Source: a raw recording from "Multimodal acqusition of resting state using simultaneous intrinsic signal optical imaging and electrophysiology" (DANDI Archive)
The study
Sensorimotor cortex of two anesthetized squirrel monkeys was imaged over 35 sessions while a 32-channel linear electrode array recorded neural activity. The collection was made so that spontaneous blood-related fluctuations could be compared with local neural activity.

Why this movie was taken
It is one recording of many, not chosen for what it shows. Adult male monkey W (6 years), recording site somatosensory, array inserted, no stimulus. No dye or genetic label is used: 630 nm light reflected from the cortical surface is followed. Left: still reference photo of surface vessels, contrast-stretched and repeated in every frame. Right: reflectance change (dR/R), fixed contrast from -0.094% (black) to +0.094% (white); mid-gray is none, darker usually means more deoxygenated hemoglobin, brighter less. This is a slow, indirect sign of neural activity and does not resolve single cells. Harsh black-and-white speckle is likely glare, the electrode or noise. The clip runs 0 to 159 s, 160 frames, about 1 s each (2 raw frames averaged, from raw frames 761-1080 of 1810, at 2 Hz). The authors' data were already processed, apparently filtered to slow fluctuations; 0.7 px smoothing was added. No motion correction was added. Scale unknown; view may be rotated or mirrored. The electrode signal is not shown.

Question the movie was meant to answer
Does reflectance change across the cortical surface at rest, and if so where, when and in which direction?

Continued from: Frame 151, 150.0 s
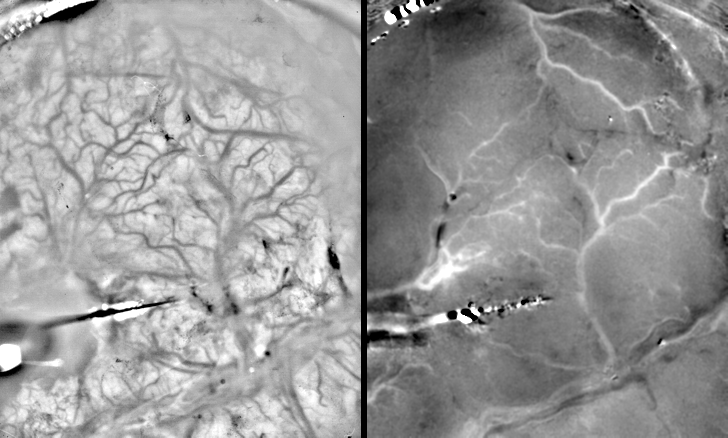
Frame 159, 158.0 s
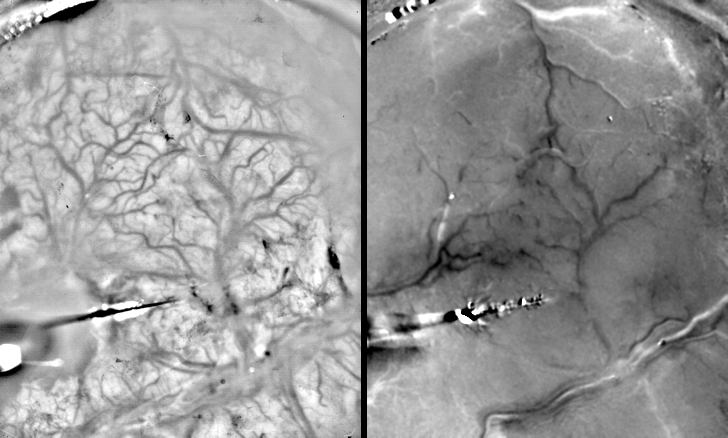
The electrode patch, the neighbour's lower branch and the lower course of the upstream trunk swing from oxygen-rich to oxygen-poor, most likely because arteries constrict and inflow falls. The arched vessel turns bright by 153 s, while patch tissue is only beginning to darken, and stays bright as the patch deepens to 158 s. Bright in this dip and dark in the last flush, it behaves like an artery feeding the patch, which favours reduced inflow over increased oxygen use, though slight movement remains possible.

Tissue near the electrode tip is darker by 151 s, the converging vein turns dark by 153-154 s, and its fine tributaries become intensely dark at 157-158 s. The neighbour's lower branch fades after 151 s and is dark by 157 s, with the shared vein following, while a focal spot darkens in the rounded territory.

The trunk's lower course darkens from 151-153 s, but the far-edge upper branch that joins it and the cortex beyond the large vessel are bright. Across the window, darker and brighter areas stay nearly equal, so the change is regional, not a general loss of oxygen.

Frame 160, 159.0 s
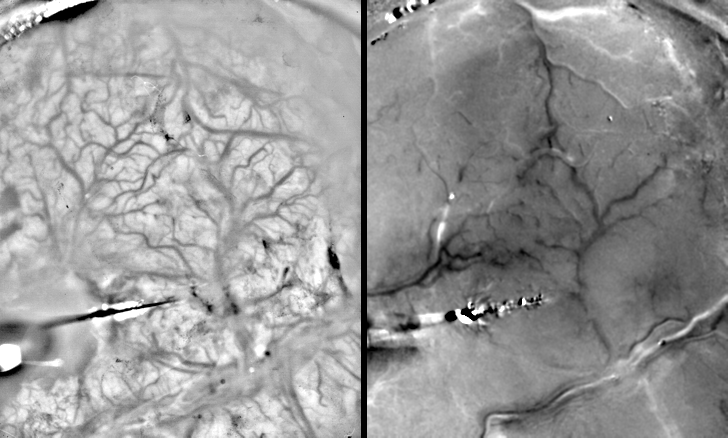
The patch is still in its oxygen-poor phase as the recording ends, with inflow probably still low. In this last second its dark venules and converging vein barely change, as expected of a process that takes several seconds to build and clear. Outer-patch tissue and a few fine branches darken slightly. The arched vessel stays bright, though its contrast is easing, and the short patch segment that has often moved with it brightens. Together they weakly support a narrowed feeding artery. The short converging-vein segment also brightens between dark stretches, so slight movement could still mimic narrowing.

Over the whole clip, the resting cortex repeatedly swings both ways, territory by territory and often out of step. Single swings sometimes show tissue ahead of its vein, but taken together most veins change within about a second of the tissue beside them. Irregular, local arteriolar tone is the likeliest driver. Whether neurons set that tone needs the electrode signal, and slow filtering and the removal of shared changes shape the apparent rhythm and opposition.

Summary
Arteriolar tone sets inflow to each cortical territory, tissue removes oxygen, and veins carry the remaining deoxygenated hemoglobin away. This resting cortex repeatedly shifted between oxygen-poor and oxygen-rich states. At 0 s the electrode patch was relatively oxygen-rich and the neighbour's veins oxygen-poor; by 38 s they had reversed. The patch dipped again near 57 s, recovered to a peak near 75 s, and dipped at 103-104 s. Its electrode-side zone then dipped alone at 121-123 s, was strongly flushed at 143-145 s, and was oxygen-poor again by 157-159 s. The rounded territory had its own dips near 48 s and, deepest, at 131-132 s.

In some swings tissue changed before its draining vein, as expected if altered inflow is followed by washout. Over the whole clip, however, most veins changed within about a second of the tissue beside them, and some slightly led, so order alone does not prove washout. Swings took several seconds at irregular intervals, so no single rhythm explains them. Changing arteriolar tone is the likeliest cause; oxygen use, a shared systemic drive and vessel movement could contribute.

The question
Yes. Reflectance changes at rest, in both directions, in tissue and most strongly along vessels. The movie shows where, when and in which direction relative to the window's average, but the cause only partly. The patch is bright at 0 s, dark at 38 and 100 s, and dark mainly near the electrode at 127 s. The neighbour's veins are dark at 0 s, bright at 38 s, and its lower veins are dark at 127 s. Opposite states at 0 and 38 s show that territories can be out of step, yet both are dark at 159 s, so they are not always opposed.

The window's average stays near zero in every frame here, as in two other recordings checked, so changes shared by the whole window have apparently been removed. Such removal can create opposing signals (PMC4923135), so opposition cannot be read as blood moving between territories or as evidence against a systemic cause. Almost all the remaining variation lies between about 0.01 and 0.1 Hz, so the spacing of the swings is partly set by filtering. With no electrode trace, the changes cannot be linked to neural activity.

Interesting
1. An arched vessel opposes the patch. Compared with its immediate surroundings it is dark in the bright patch at 0, 20, 72 and 143 s, and bright in the dark patch at 38, 100, 136 and 159 s; it tends to darken about 2 s before the patch brightens. At 57 and 121 s it barely changed. It may be an artery widening and narrowing ahead of each swing, and at 147-149 s a dark branch links it toward a straight vessel that could feed it. Moderately confident, since movement could mimic this. Test: measure its diameter in motion-corrected raw frames, or by two-photon imaging.

2. Light and dark strands run side by side in the shared vein and large vessel, often matching their feeding branches (27, 77 s). In the shared vein the far edge tends to follow the neighbour's lower branch, while the patch edge follows the patch's central vein more closely. Blood from different territories may flow unmixed, so a vein's signal would depend on where across it one measures. Moderately confident; vessel shifts also make paired edges. Test: laser speckle imaging, or dye injected into one branch.

3. A small spot in the rounded territory becomes darker than its surroundings in the same place at 65-78, 120-130 and 156-159 s, and weakly at 0 s. It could be a site of recurrent oxygen use or a poorly supplied microvascular unit. Low confidence from so few episodes in one recording. Test: check recurrence across sessions, with multi-wavelength imaging and an electrode there.

